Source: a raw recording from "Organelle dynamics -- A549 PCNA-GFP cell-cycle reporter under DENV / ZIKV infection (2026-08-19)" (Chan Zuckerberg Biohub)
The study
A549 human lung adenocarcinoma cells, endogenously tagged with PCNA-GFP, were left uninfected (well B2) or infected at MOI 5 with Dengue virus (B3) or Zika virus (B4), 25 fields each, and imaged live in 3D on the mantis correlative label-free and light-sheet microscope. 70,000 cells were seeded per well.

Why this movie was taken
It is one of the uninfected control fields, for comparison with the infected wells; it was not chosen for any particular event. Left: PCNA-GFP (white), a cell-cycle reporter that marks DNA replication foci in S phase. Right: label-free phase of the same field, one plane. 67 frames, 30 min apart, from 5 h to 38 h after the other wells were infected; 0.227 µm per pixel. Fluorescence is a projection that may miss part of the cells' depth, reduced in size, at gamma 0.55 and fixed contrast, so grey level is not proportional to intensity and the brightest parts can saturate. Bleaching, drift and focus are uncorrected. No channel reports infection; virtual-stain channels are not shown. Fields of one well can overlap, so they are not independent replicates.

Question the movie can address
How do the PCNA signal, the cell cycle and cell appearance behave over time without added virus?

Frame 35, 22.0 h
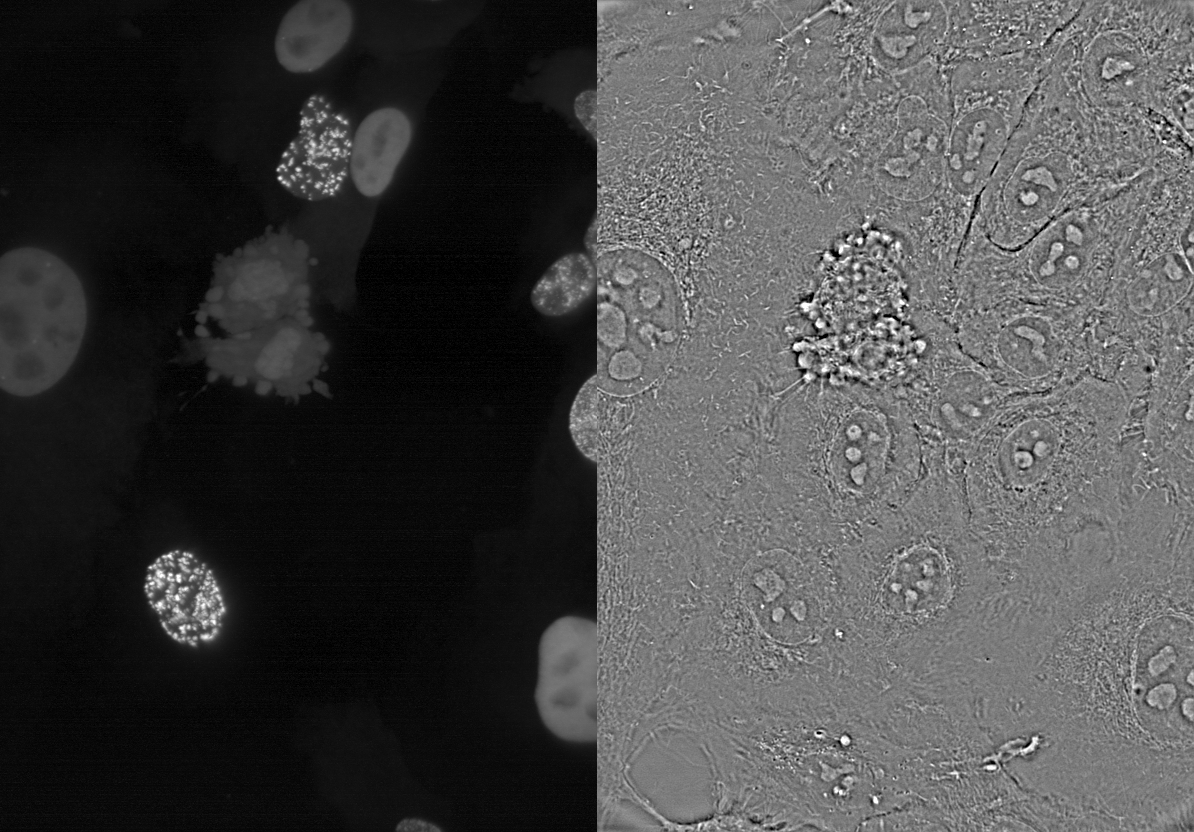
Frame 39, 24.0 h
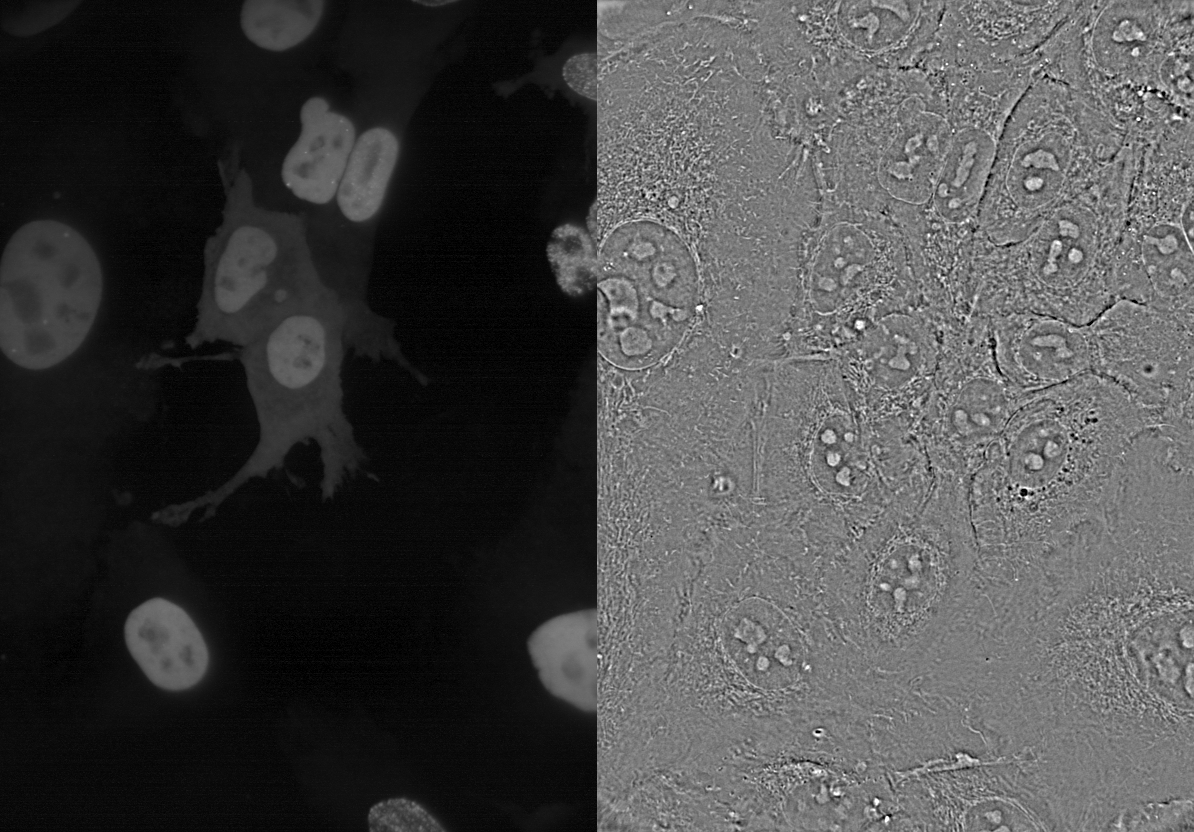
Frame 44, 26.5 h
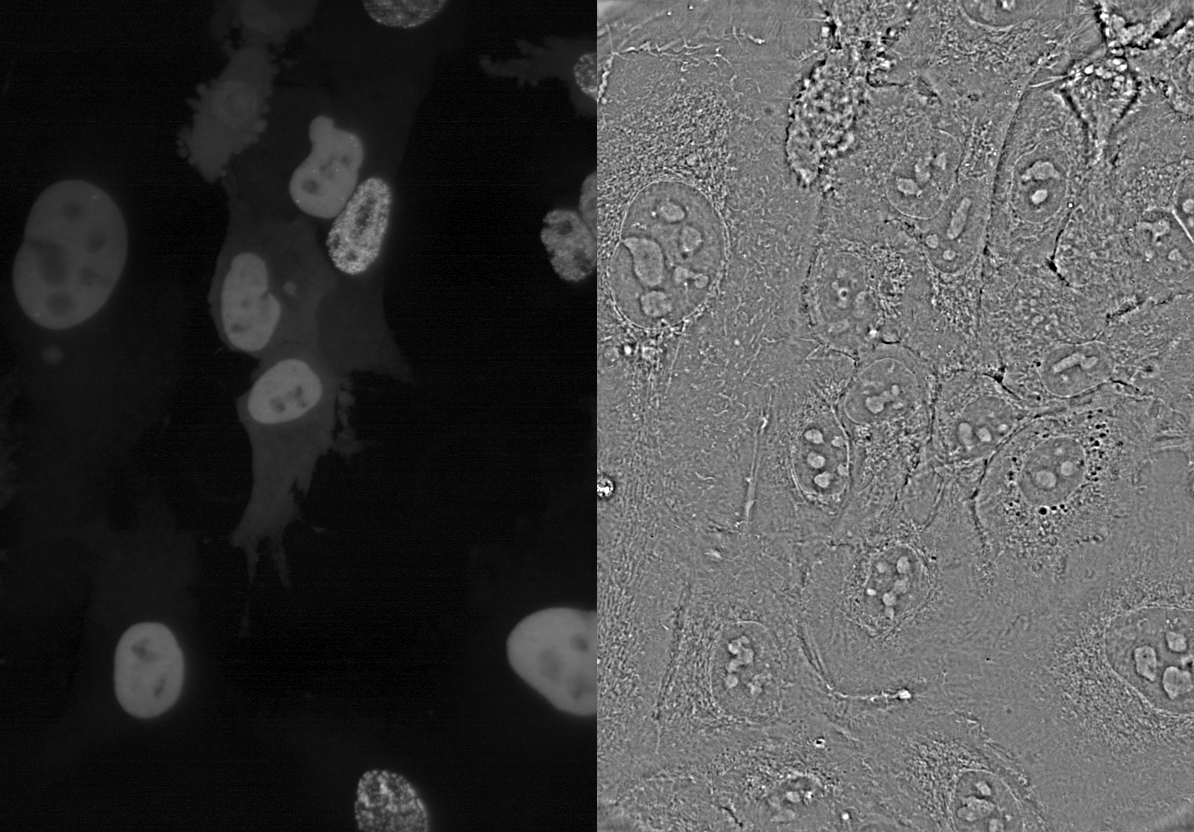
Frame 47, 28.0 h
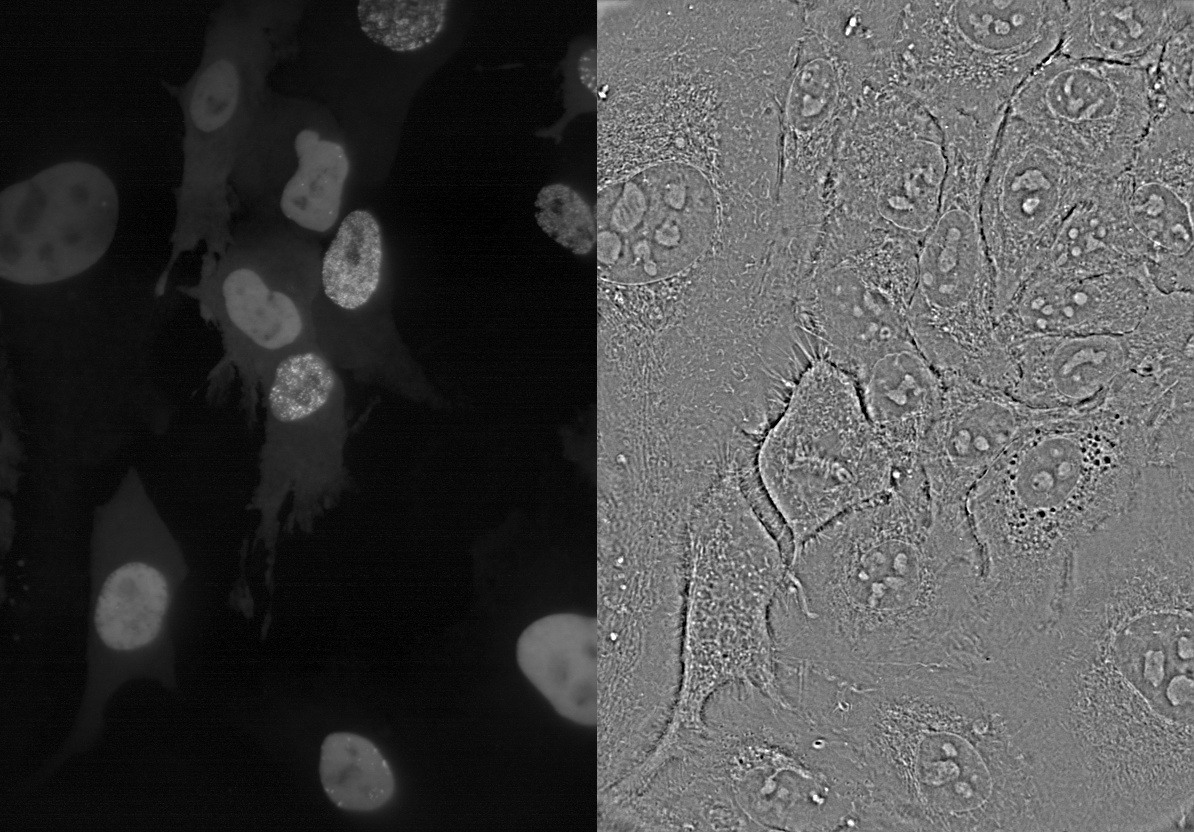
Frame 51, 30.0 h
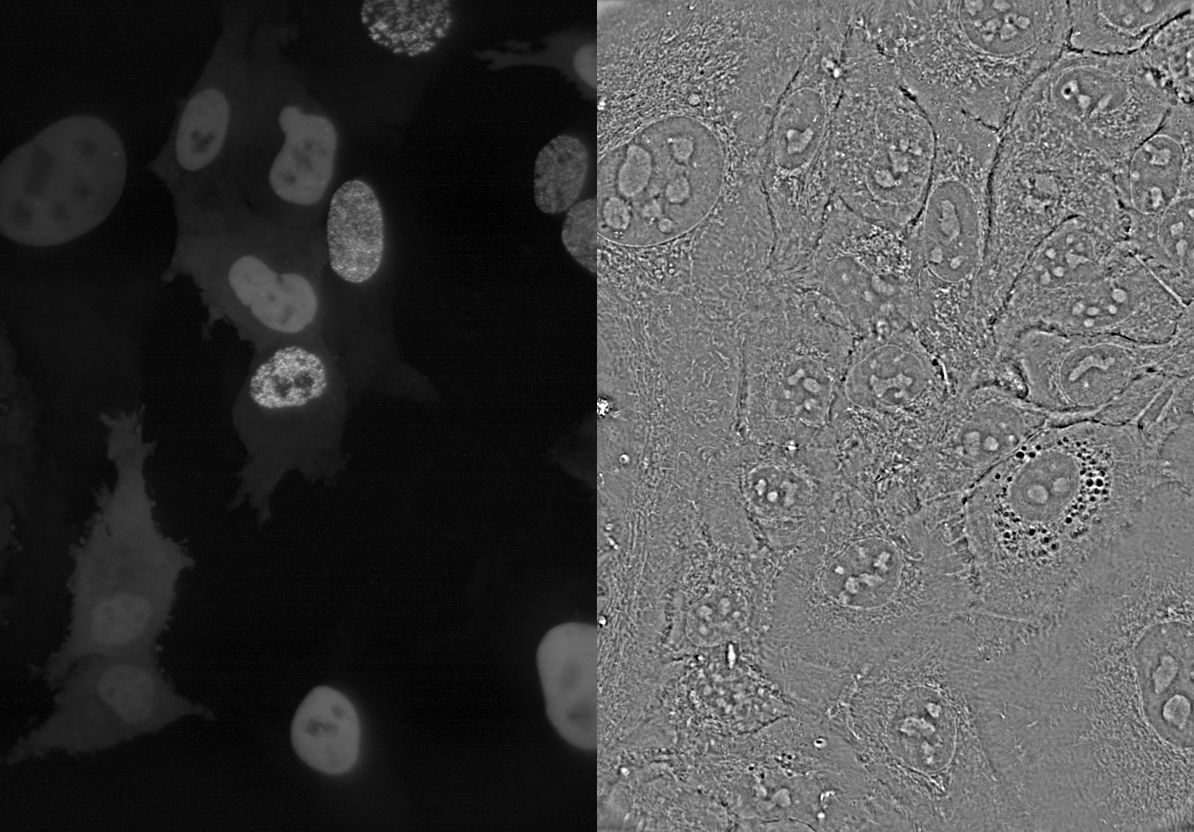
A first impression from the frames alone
Sister cells diverge: one replicates 6 h after division, the other stays smooth for 16 h. Seen: after the split at 22.0 h the lower daughter loads PCNA foci at 28.0 h and still replicates at 38 h; the upper daughter, touching it and sharing its surroundings, forms no foci. Established: sisters usually resemble each other in cycle timing, and inherited damage or missegregation can arrest one through p53-p21; A549 keeps wild-type p53. Inference: an asymmetrically inherited lesion is a better candidate than local environment, because neighbourhood and light dose are nearly matched. This occurs without added virus, so a stalled cell alone is not an infection sign.

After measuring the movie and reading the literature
One sister cell copies DNA, the other waits
After one uninfected lung cancer cell divided, one daughter began copying its DNA about six hours later while the other had not visibly started by the end of the film, 16 hours after division; 3 of 12 sister pairs scored in five control films were this uneven, for reasons the films cannot show.

First, what cannot be tested: there is no p21, DNA-damage or DNA marker, no perturbation and no full stack, so the cause of the difference is open.

What is seen is solid. An uninfected A549 cell divided at 22.0 h. The lower daughter showed faint PCNA foci at 27.5 h, clear ones at 28.0 h, and was still replicating at 38 h. The upper one, touching it, looked smooth in every frame to the end, 16 h after division. The lower's foci index jumped from about 0.06 to 0.27-0.40; the upper's stayed at 0.06-0.07, except two late frames that I attribute to the mask reaching the sister. The projection could hide a few foci, but hardly a whole S phase.

Two measurements complicate the story. The silent cell did not lose PCNA, as quiescent cells can; it rose to the level its sister had just before S and levelled off. It also carried a micronucleus-like body that the first reader overlooked. That suggests a missegregated chromosome, but in field 0007 a daughter with two such bodies replicated while its sister without one stayed smooth, and 2 of 3 daughters with such bodies replicated. A micronucleus is not sufficient.

Across five uninfected movies of this well, 3 of 12 scored pairs differed by 10 h or more, and 9 of 12 by 0-3 h. The three come from two fields: 1 of 1 here, 2 of 3 in field 0007, none of 8 elsewhere. Both-silent pairs could not be scored. Sisters were only weakly more alike than shuffled pairs (p 0.05-0.11). One of the three silent sisters began to show foci about 26 h after birth, so silence need not be permanent arrest.

This fits known biology. In A549 with tagged PCNA, about 21% of unperturbed cells drop CDK2 activity after mitosis in a p21-dependent way (PMC11876327); independent pausing at that rate would split about a third of pairs, compatible with 3/12 (inference). In RPE1, 29% of divisions leave a 53BP1 focus in one sister only (PMC5364389). The first reader's unequally inherited lesion is plausible, but ordinary G1 variability explains these counts as well.

Practical point: in these control films nuclei stayed smooth for 16-26 h without added virus, so smoothness alone is not a sign of infection. Infected movies were not opened. A clean example of an ordinary finding.

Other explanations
1. Ordinary G1 variability, no inherited lesion. For: G1 spanned 5 to at least 26 h; sisters only weakly more alike than shuffled pairs (median difference 2.0 against 3.6 h, p about 0.05; mean 4.1 against 5.2 h, p about 0.09; without the main pair p about 0.11; silent cells entered as if S began at the last frame). Against: the 10-13.5 h gaps stand apart from the 0-3 h ones, though with 12 pairs. About 35%.
2. Missegregation/micronucleus. For: micronucleus-like body and lobed nucleus in this silent daughter; pair B's silent cell is lobed. Against: of 3 daughters with micronucleus-like bodies followed, 2 replicate (field 0007, S at frames 33 and 40), and in pair D it is the sister without a visible one that is silent; lobed daughters in fields 0136 and 0106, and pair B's own lobed sister, enter S. Not sufficient alone; as contributor here about 15%.
3. Local environment or light. The sisters touch and share the field, but contact differs and discordance clusters by field. About 10%.
4. Projection, focus or display hiding foci. The silent nucleus has a sharp outline and nucleoli while adjacent nuclei show foci; stacks not available. About 3%.
5. Wrong sister assignment. Both followed from telophase (frame 35). About 1%.

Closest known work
Nearest: PMC11876327 (opened, passages): A549 with endogenous mRuby-PCNA; spontaneous p21-dependent quiescence in full medium, about 21% CDK2-low after mitosis; paused cells described as re-entering the cycle. Same line, same kind of reporter, same suspected state; the passages read show no sister comparison. What is left as new is only a 12-pair sister comparison in A549, too small to stand alone.
PMC5364389 (opened, passages): RPE1 with PCNA, p21 and 53BP1 reporters; sister G1 lengths correlate R=0.53; only one sister has a 53BP1 focus in 29% of divisions; 22% enter post-mitotic arrest. Proposed mechanism, in another line, with the reporters this movie lacks.
PMC5464964 (opened, passages): endogenous PCNA reporter; 68% of sisters developed distinct cyclin D1 kinetics and differed in G1 length; loss of PCNA marks quiescence after serum starvation, which is not seen here.
PMC6505630 (abstract only): micronuclei from lagging chromosomes; sister S-entry timing not in the abstract.
PMC5533606: not available, known only as cited in PMC11876327.

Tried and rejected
Automatic local-threshold segmentation merged or split touching nuclei, so I used seeded tracking plus viewing; trackers still leak at times (upper at 65-66; lower and D at some frames; B's sister early). Other pairs' onsets were read by eye from sheets at 1-h spacing, good to about ±1 h, unblinded, one reader. Pairs where a daughter left before S, or where neither sister entered S, were not scored, so both-silent pairs are missing, mean sister likeness is biased and 3/12 is not an unbiased rate. Pair Q (field 0106: one daughter about 17 h in G1, sister left) was excluded. Rejected: micronucleus as a sufficient cause (pair D, and 2 of 3 replicate); permanent arrest as a general reading of silence (pair B, 1 of 3).

